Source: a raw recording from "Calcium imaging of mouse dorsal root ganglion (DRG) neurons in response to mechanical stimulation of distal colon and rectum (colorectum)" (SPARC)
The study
Mouse colorectum, spinal nerves and T12 to S1 dorsal root ganglia (DRGs) were kept connected in a superfused chamber. The collection was made to map which DRG neurons respond to distension, mucosal shear and chemicals applied to the colorectum.

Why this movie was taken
One of many recordings, not chosen for what it shows. It films the L1 DRG of mouse 20200328 (male, 18.7 weeks, zymosan group; the record does not explain the group). The file name indicates mucosal shear (fluid flow along the lining); 'Lyr2' may mean a second focal layer, which is unsure. VGLUT2 sensory neurons express GCaMP6f (brighter when calcium rises); only a small share serve the colon. Widefield. Top: fluorescence as deposited, reduced in size. Bottom: same field, aligned, each spot's rise over its baseline relative to its surroundings (black none, white 4%), lightly smoothed in space and time; it hides field-wide changes, and focus shifts, movement, debris or dust can light it up. 175 frames, one in 12 of 2100, so brief events can be missed. No time stamps, scale or stimulus onset; complete recordings of this series last about 30 to 35 s.

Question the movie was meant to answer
Do any neurons in this ganglion change calcium during the recording with mucosal shear, and if so which, when and for how long?

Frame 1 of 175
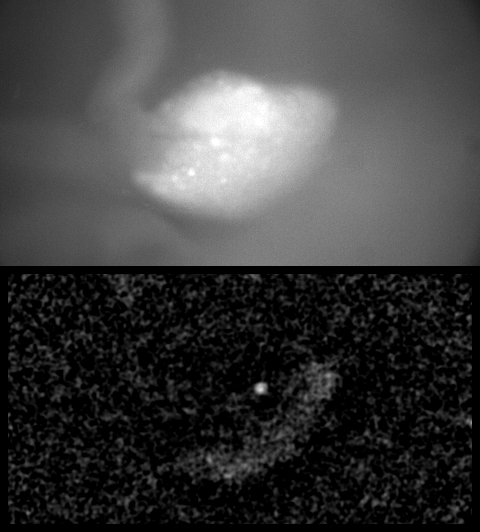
The ganglion holds the cell bodies of sensory neurons whose single axon splits, one branch running to the periphery and the other to the spinal cord. L1 neurons reach the colorectum mainly through the lumbar splanchnic pathway. Normally, fluid shearing the mucosa would open mechanically gated channels in the endings of sensitive afferents. Spikes would then travel to the ganglion, invade the soma and open voltage-gated calcium channels, so GCaMP6f brightens. Most cells here serve skin, muscle or other organs, so only a few responders, or none, would be expected.

At the start the ganglion is mostly quiet. Several somata near its tapered end, by the pale strand that is probably nerve or root, glow steadily but show no rise in the baseline map, so they probably have high GCaMP expression or resting calcium rather than a current response. One compact, soma-sized spot inside the ganglion is already above its baseline. It is probably a neuron with raised calcium, either firing spontaneously or still recovering from earlier activity; with stimulus onset unknown, it cannot be tied to shear. The diffuse crescent along the ganglion's far margin lacks cell outlines and more likely reflects a slight focus or position shift than many neurons firing together.

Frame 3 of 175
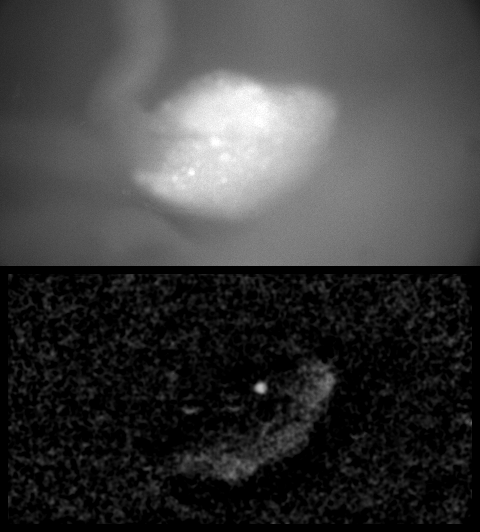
The one neuron that stood above its baseline keeps its calcium raised at about the same level, and no other soma has clearly joined it. If this recording has the usual length of the series, the interval is only about 0.4 s. In DRG somata recorded in a similar colorectal preparation, GCaMP6f usually takes 1 to 2 s to return to baseline after activity (PMC6513768), so little change is expected in so short a time. The steady signal therefore fits continued firing or slow recovery from a burst before the recording began. With no rise captured, shear cannot be named as the cause.

The marginal band persists without resolving into individual cells, and faint thin streaks now stand out along the groove crossing the ganglion. Signals that follow tissue edges rather than filling round somata probably come from slight displacement or a focus change, which supports the earlier reading that this band is not a population response.

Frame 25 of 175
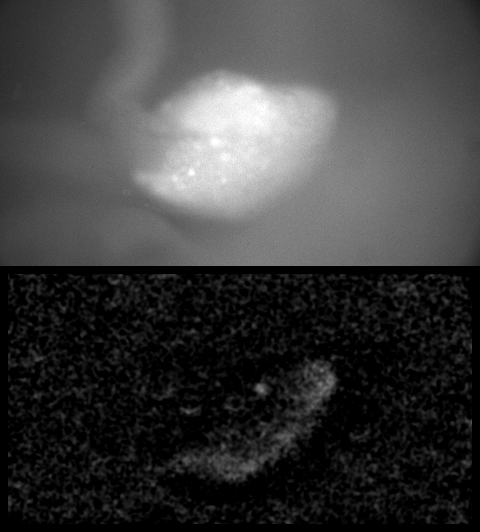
The one active neuron is slowly losing calcium but is still far from rest. Its soma declines unevenly over about 4 s, at the usual recording length, and ends with roughly 60 to 70% of its starting rise, still a compact spot well above the flicker. Without new spikes, GCaMP6f in DRG somata of a similar colorectal preparation usually returns to baseline within 1 to 2 s (PMC6513768), so firing that slows gradually explains this decline better than passive recovery from a burst before the recording. Slow clearance after a heavy calcium load remains possible: the soma pumps calcium out and into the endoplasmic reticulum, while mitochondria can take up calcium and release it later, stretching recovery to seconds. A small focus drift could also contribute. The onset was missed, so a link to shear remains untested.

No other soma shows a clear, lasting rise, so there is no sign of newly recruited shear-sensitive neurons. The marginal band and groove streaks persist while the neuron fades, consistent with their being displacement effects rather than cell signals.

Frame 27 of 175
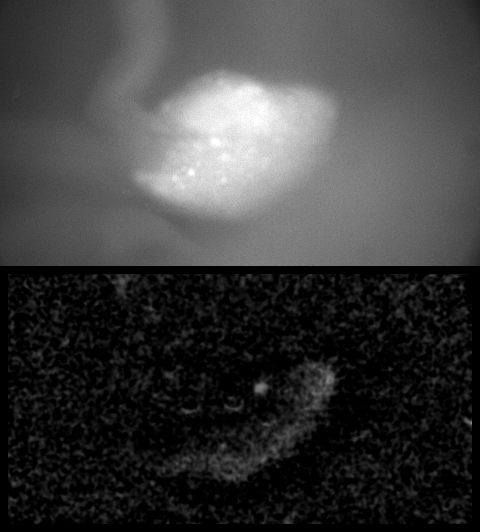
The active neuron still holds some calcium above its baseline, and its decline does not visibly continue over this short interval, about 0.4 s at the usual recording length. Its soma looks as strong as before, or marginally stronger, but the difference is within the flicker between frames and is not evidence of new spikes. A slow tail of calcium clearance would change little in this time, while occasional spikes could also hold the level up. The plateau is therefore compatible with tapering activity but does not exclude slow recovery.

No other soma fills with signal, so there is still no recruitment that could be linked to shear. Two thin curved rims are now clearer near the groove. A neuron whose calcium rises should brighten across its body, so one-sided rims more likely mark a slight displacement of cell or tissue edges, as probably does the persisting marginal band.

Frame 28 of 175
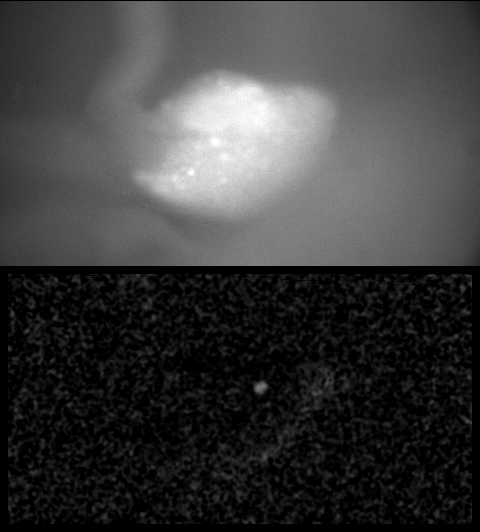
The active neuron keeps its calcium raised while the tissue around it appears to shift. Within about 0.2 s, at the usual recording length, the band along the ganglion's margin nearly vanishes over its whole length and the curved rims near the groove disappear, yet this soma stays compact and about as strong. Calcium clearance in many separate neurons would be unlikely to finish so quickly and in step, so the ganglion probably moved or changed focus, returning closer to its baseline position. This is the strongest evidence so far that the band and rims were not neuronal responses. Because the soma's signal survives the shift, displacement is also a less likely explanation for it, leaving slow calcium recovery or continued spiking.

A small jolt from fluid flow or a tug on the attached nerve could have moved the ganglion, but that is a guess and does not mark shear onset. No other soma gains calcium with the movement, so there is still no sign of recruitment.

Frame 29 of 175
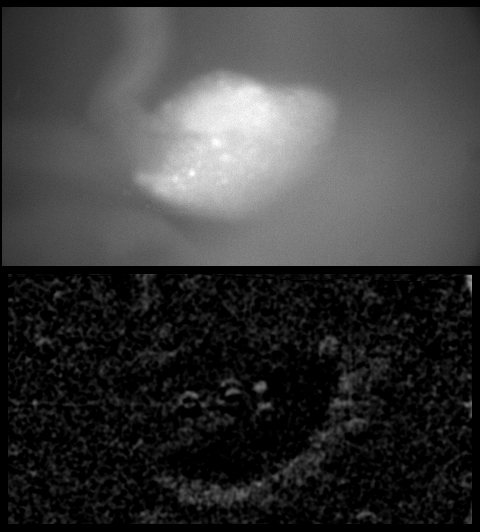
The ganglion keeps moving and swings past its baseline position, and no new neuron clearly raises its calcium. Within about 0.2 s, at the usual recording length, a marginal band returns, but now along the outer side of the margin rather than just inside it, and the crescents near the groove reappear on the opposite side of their dark centres. Continued travel in one direction would reverse the signals this way; neurons firing together would not switch sides. The whole field also dims by 1 to 2%, background included, which again points to a mechanical or optical change. Blank strips along two edges of the fluorescence image suggest the deposited frames had already been shifted to follow a larger movement. Flow or a pull through the attached nerve could have caused it, but that is a guess.

The active neuron remains a compact spot above its baseline. It looks slightly smaller and weaker, but movement blur or a focus change could account for that, so it does not show faster calcium clearance. A short, flattened patch appears just beside it. A second neuron brightening cannot be excluded, but because it arrives with the crescents and does not fill a round soma, it is more likely displacement. A real calcium response should outlast the movement.

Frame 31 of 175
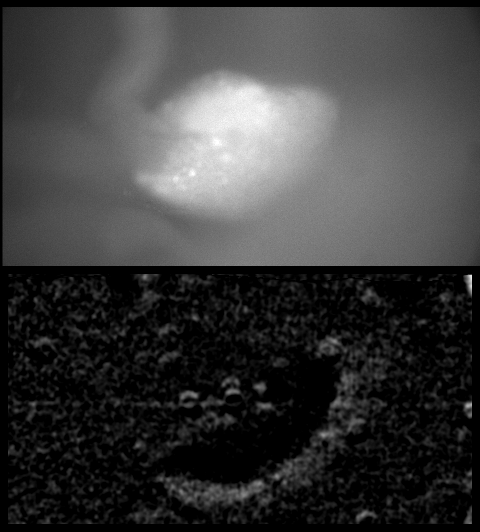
The ganglion stays displaced instead of springing back, so the movement I guessed was a small jolt now looks more like a sustained shift. Over about 0.4 s, at the usual recording length, the marginal band persists, the tissue just inside it stays below baseline, and the bright-and-dark pairs near the groove keep their form. Those pairs are thin caps over dark centres rather than filled somata, so they more likely come from fixed marks lying against tissue that has moved than from neurons taking up calcium. Flow or nerve tension could hold the ganglion in its new place, but that is a guess.

The active neuron stays above baseline but looks slightly weaker. Continued calcium clearance would explain this, but so would its soma leaving focus, so I would not time its recovery from these frames. The flattened patch beside it persists without rounding into a soma; because the displacement also persists, it remains unresolved. No new neuron shows a convincing calcium rise that could be linked to shear.

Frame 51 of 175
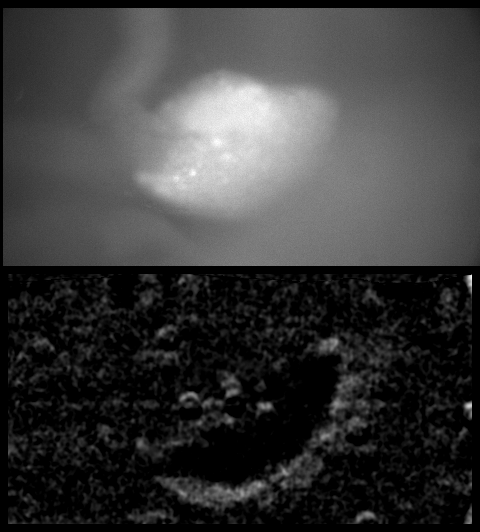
The one active neuron holds a reduced calcium level for a time and then loses most of what remains. For roughly the first 2.5 s of this interval, which lasts about 4 s at the usual recording length, its soma stays near 40 to 45% of its starting rise, then drops to about a fifth within the last second or so. The ganglion stays displaced throughout, with its marginal band little changed, so this further dimming is harder to blame on movement than the earlier drop, although a small whole-field dimming comes with it and a focus drift could add to it. In comparable DRG recordings GCaMP6f usually recovers within 1 to 2 s (PMC6513768), so the shelf suggests spikes that kept topping up calcium and then stopped. Slow release from mitochondria could produce a similar shelf, so the cause is not settled.

The flattened patch beside it neither fades nor rounds into a soma. It persists with the displacement, so it is probably a shifted steady cell, a tissue edge or a fixed mark. The crescents near the groove strengthen slightly and a faint glow appears at the tapered end, suggesting that the tissue is still creeping. No soma shows a convincing new rise, so no shear response is evident.

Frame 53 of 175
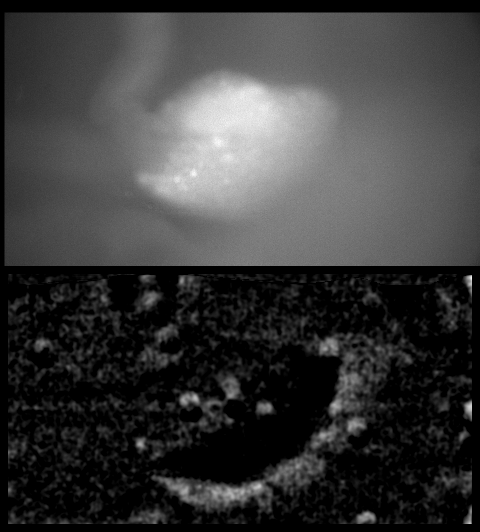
The one active neuron no longer stands clearly above its baseline. Its last faint trace sinks into the flicker over about 0.4 s at the usual recording length, as expected if calcium clearance is nearly complete, though the added movement could also hide a weak remnant.

The ganglion is meanwhile displaced a little further. The blank strip along the edge of the deposited image widens, and bright-and-dark pairs strengthen together with the same orientation, including several outside the ganglion where no sensory somata lie. Shared calcium entry cannot explain those. They are probably dust or other fixed marks that shift relative to the aligned tissue, and the similar pairs near the groove are probably the same.

The patch beside the active neuron is now fuller and rounder, and a small spot sharpens at the tapered end. Because both grow in step with the displacement, neither is convincing evidence of a neuron responding to shear.

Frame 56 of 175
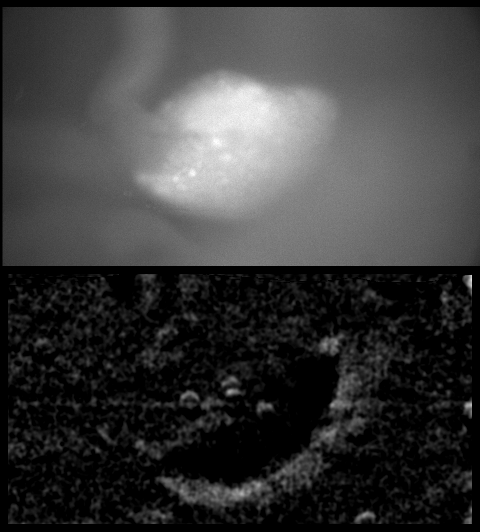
The ganglion is moving partway back, and no neuron shows a convincing new calcium rise. After little change at first, the blank strips along the edges of the deposited image narrow within about half a second, at the usual recording length. The bright-and-dark pairs weaken together, including those outside the ganglion, and the spot at the tapered end fades. This reversal supports reading those signals as displacement, perhaps as flow or nerve tension eases, although the cause is a guess.

Near the groove, the rounded spots thin into caps, and one elongated patch resolves into two short stacked arcs. The lower arc brightens while most other signals fade, so a neuron there deserves watching, but it does not fill a soma and more likely marks edges crossing at the new position. No round soma regains a clear signal as the movement eases, which favours nearly complete calcium recovery in the earlier active neuron over masking by movement. The marginal band dims but persists, so the return is incomplete.

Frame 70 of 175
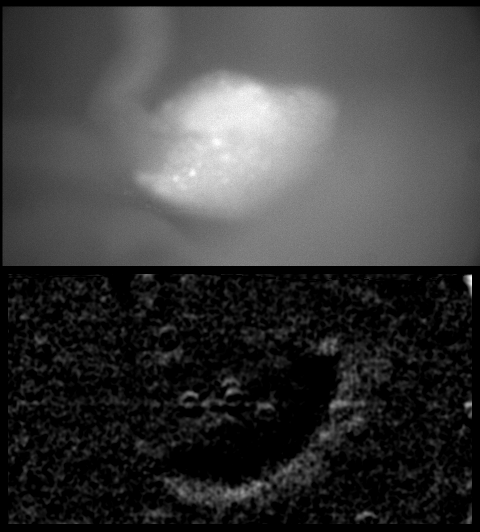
No neuron shows a convincing new calcium rise over this interval, about 2.5 s at the usual recording length, and the earlier active soma does not visibly regain signal. For that cell, this continued silence fits completed calcium clearance without a fresh burst, although sparse sampling could miss a brief one.

The lower of the two stacked arcs, which I flagged as worth watching, persists without filling a soma. It and its neighbour stay thin rims over dark centres, and a fainter ring of similar form appears beyond the ganglion's edge near the pale strand. Fixed optical marks moving relative to the aligned tissue are therefore likelier than cells taking up calcium. A straight line also crosses both ganglion and background, so the streaks I placed along the groove probably include a camera line rather than tissue edges alone.

The ganglion seems to have settled, still displaced: its marginal band weakens only slightly. The sampled frames still give no evidence of shear-driven recruitment.

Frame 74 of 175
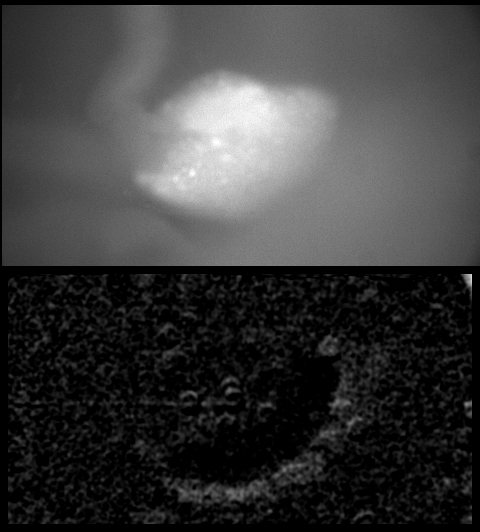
The ganglion is easing slightly further toward its baseline position, and no neuron shows a convincing new calcium rise. Over about 0.7 s, at the usual recording length, the marginal band, the thin arcs near the groove and the faint ring beyond the ganglion all weaken gradually together. Neurons clearing calcium would not share this decline with a mark lying outside the ganglion, so a slow relaxation of the tissue explains it better.

A patch at the edge of the ganglion's shoulder, at the end opposite the taper, becomes more compact and rounder. It hardly brightens, standing out mainly as the band beside it fades, and it sits on the boundary with a partly ring-like form. It is probably a displaced edge or a fixed mark, although a neuron there cannot be excluded; a real response should rise independently of the movement. The earlier active soma stays at baseline, so there is still no evidence of a response to shear.

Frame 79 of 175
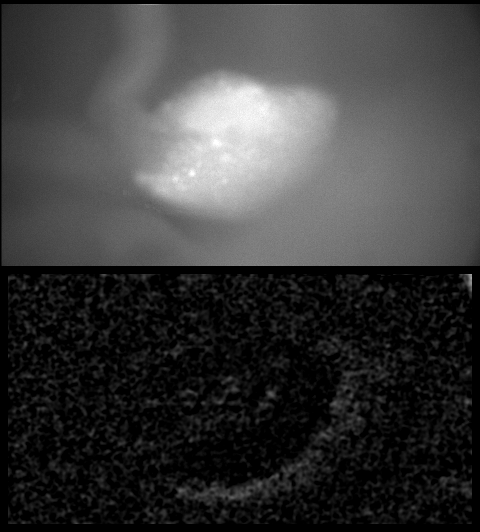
A second neuron may be gaining calcium inside the ganglion while the displacement signals fade. Over about 0.9 s, at the usual recording length, the marginal band, the stacked arcs, the faint ring outside the tissue and the straight line all weaken gradually, as slow relaxation would predict, and the flattened patch beside the first active neuron ends weaker with them. The rounded patch on the shoulder fades too, which weakens the case for a neuron there.

Between the groove and the far margin, a compact spot instead strengthens steadily, roughly doubling in the map, and becomes the clearest soma-like signal in the ganglion. Its centre lies about one soma-width from the first active neuron, so it is not that cell's calcium re-emerging. A modest burst of spikes opening calcium channels in a neighbouring neuron would explain it. A steady soma coming back into register could look similar, so persistence after the tissue settles would favour calcium, and nothing yet ties the rise to shear.

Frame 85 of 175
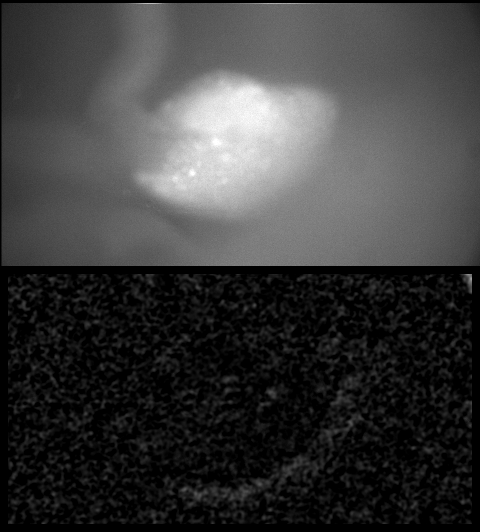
The second candidate neuron, between the groove and the far margin, keeps most of its calcium signal while the tissue around it settles. Over about 1 s, at the usual recording length, its spot peaks early, dips by about a quarter in the second half and stays compact and above the flicker. The stacked arcs and the marginal band weaken over the same period as the ganglion keeps easing toward its baseline position. An edge or fixed mark coming back into register should move or fade with them, whereas this spot stays in one place, so a neuron holding raised calcium is becoming the likelier explanation. The dip could be a pause between spikes, but it is small enough to be flicker.

The marginal band is still faintly present, so the tissue has not fully settled and the persistence test is unfinished. No other soma gains a lasting signal, and nothing yet shows that shear recruited this one.

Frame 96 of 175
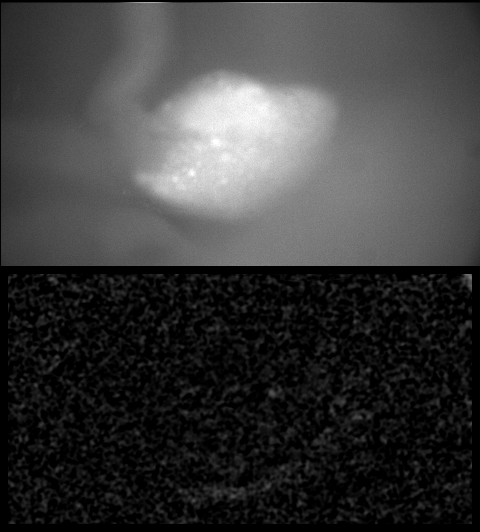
The second neuron holds its raised calcium while the displacement signals around it disappear. Over about 2 s, at the usual recording length, the stacked arcs sink into the flicker and the marginal band thins to a trace, yet the spot between the groove and the far margin stays compact, strengthens a little and only eases at the end. It also keeps its place in the tissue while the ganglion is still creeping, as a cell should and a fixed optical mark should not. This largely meets the persistence test and favours calcium over realignment.

Continued low-rate spiking could maintain such a small, steady signal, as could slow clearance after a burst. Because the spot lies about one soma-width from the first active neuron, it is more likely a neighbour than that cell's remnant. It shows no sharp rise, and no other soma gains signal, so there is still no evidence that shear recruited it.

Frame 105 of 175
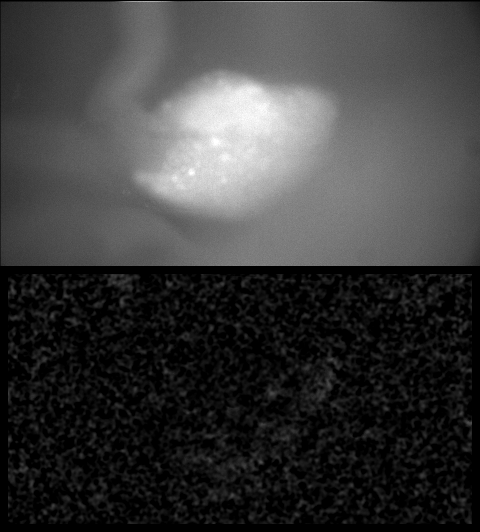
The small site between the groove and the far margin still stands faintly above its baseline, so a neuron there with slightly raised calcium remains plausible. Over about 1.7 s, at the usual recording length, it stays compact and roughly steady while the marginal band breaks up, then looks weaker and more blurred at the end. A misaligned edge should have faded with the band, so this persistence modestly favours calcium, held up by occasional spikes or slow clearance. The final dimming is within flicker and does not time a recovery.

A broad, diffuse glow meanwhile builds between this site and the shoulder, with a fainter one inside the far margin where the band was. Deep, out-of-focus neurons could brighten this way, but neither glow contains a soma outline, and both emerge as the band dissolves. The ganglion is more likely changing position or focus again, rather than simply settling at baseline as I had suggested. No clear recruitment by shear is visible.

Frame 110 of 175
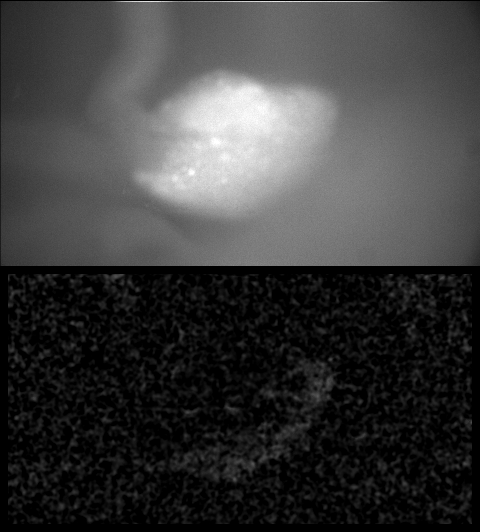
The second neuron keeps its calcium raised while the ganglion shifts slightly away from its baseline position or focus again. Over about 0.9 s, at the usual recording length, its spot between the groove and the far margin stays compact and roughly steady, then dips in the final frame. That dip is within the flicker and coincides with the returning displacement signals, so it does not time a recovery. The steadiness fits continued low-rate spiking or slow clearance; no new burst appears, and nothing links the signal to shear.

The two diffuse glows strengthen gradually and join into one continuous crescent just inside the far margin, from the shoulder along the ganglion's length, and thin arcs near the groove reappear by the end. This joining argues against separate groups of deep neurons brightening. The build-up is smoother than the earlier displacement, so slow tension or focus creep is a reasonable guess. No other soma shows a convincing new calcium rise.

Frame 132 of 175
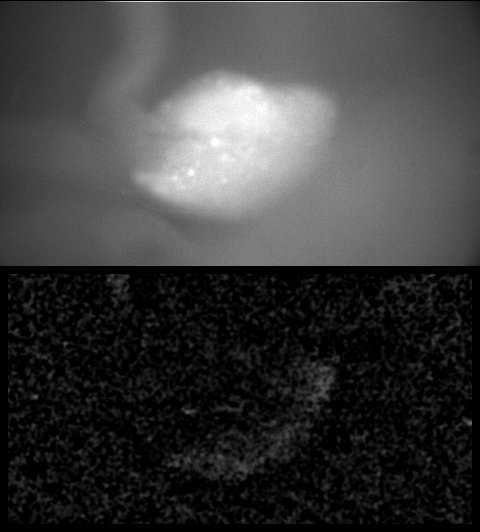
The second neuron returns gradually toward its resting calcium level. Over about 4 s, at the usual recording length, its spot between the groove and the far margin is first still compact and as strong as before, then dims by roughly half and ends faint and blurred. The ganglion keeps nearly the same position while this happens, so movement is a poor explanation. Spiking that slowed or stopped, with pumps then removing the calcium, would produce such a decline. Its pace is slower than the 1 to 2 s in which GCaMP6f usually recovers in comparable DRG somata (PMC6513768), which favours activity that tapers off. Nothing ties its timing to shear.

The crescent inside the far margin persists and becomes slightly denser, mainly toward the shoulder, without resolving into round somata. Deep neurons holding raised calcium could give a diffuse glow, but its continuity along the margin still favours slow tissue creep. A faint patch also becomes clearer on the pale strand, far from the somata. Axonal calcium is conceivable if the strand is nerve or root, but a small bend or focus change is likelier. The first active soma shows no fresh burst.

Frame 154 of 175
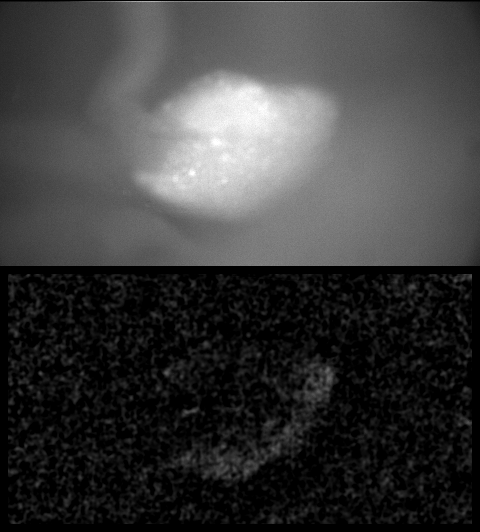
The second neuron finishes returning to its resting calcium level. Its spot between the groove and the far margin keeps dimming and merges with the flicker after about 2 to 2.5 s of this interval, which lasts about 4 s at the usual recording length. The ganglion hardly changes position while it goes, so the loss is probably calcium clearance with little new firing rather than realignment. The first active soma also stays quiet.

The crescent inside the far margin persists, slightly stronger toward the shoulder, and the thin arcs near the groove keep their form without filling a soma. Near the taper a compact thickening of the crescent comes and goes; a neuron there is possible, but it has no soma outline. Late in the interval a faint glow appears along the opposite edge of the ganglion, ending with a small spot where the tissue meets the pale strand. A neuron there could be starting to take up calcium, but the spot is weak and lies on the boundary, so a further change of focus or shape is likelier; persistence as a round soma would be needed.

The strand's faint patch fades while the crescent holds, which gives no support for axonal calcium. Shear-driven recruitment remains unproven.

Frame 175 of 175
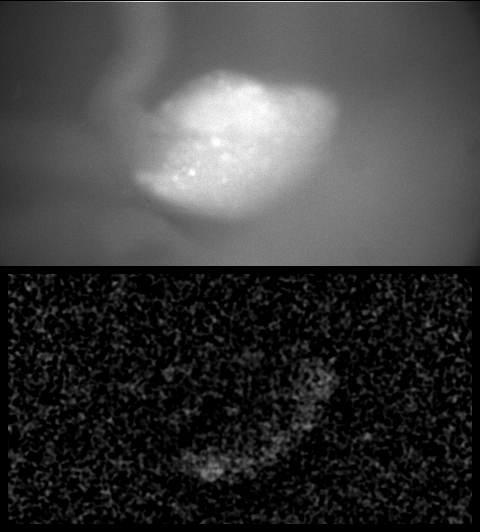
The recording ends, about 4 s later at the usual recording length, with no neuron showing a calcium rise that can be linked to shear. A thin arc near the groove swings from the lower edge of its dark centre round to the side and then back within about 2 s. A soma taking up calcium should brighten throughout, so this is better explained by a brief sideways shift of the ganglion and its return. The second neuron's site brightens faintly again, to about half its earlier level, and stays so to the end. A few new spikes there are possible, but the spot is blurred, begins during the sideways shift and lies close to the crescent.

The spot where tissue meets the pale strand stays small, weakens by about a third and persists on the boundary without becoming a round soma, so it remains unresolved. The crescent's end nearest the taper grows more compact in the last second or so. A neuron starting to fire is possible, but the patch is blurred, noise is higher in the final frame, and its persistence cannot be tested.

Overall, one soma clearly held raised calcium, already present at the start and gone after about 10 s. A neighbouring one probably followed, from about 13 s to 26 s. Without stimulus timing, neither can be called a shear response, and movement or sparse sampling could hide small or brief ones.

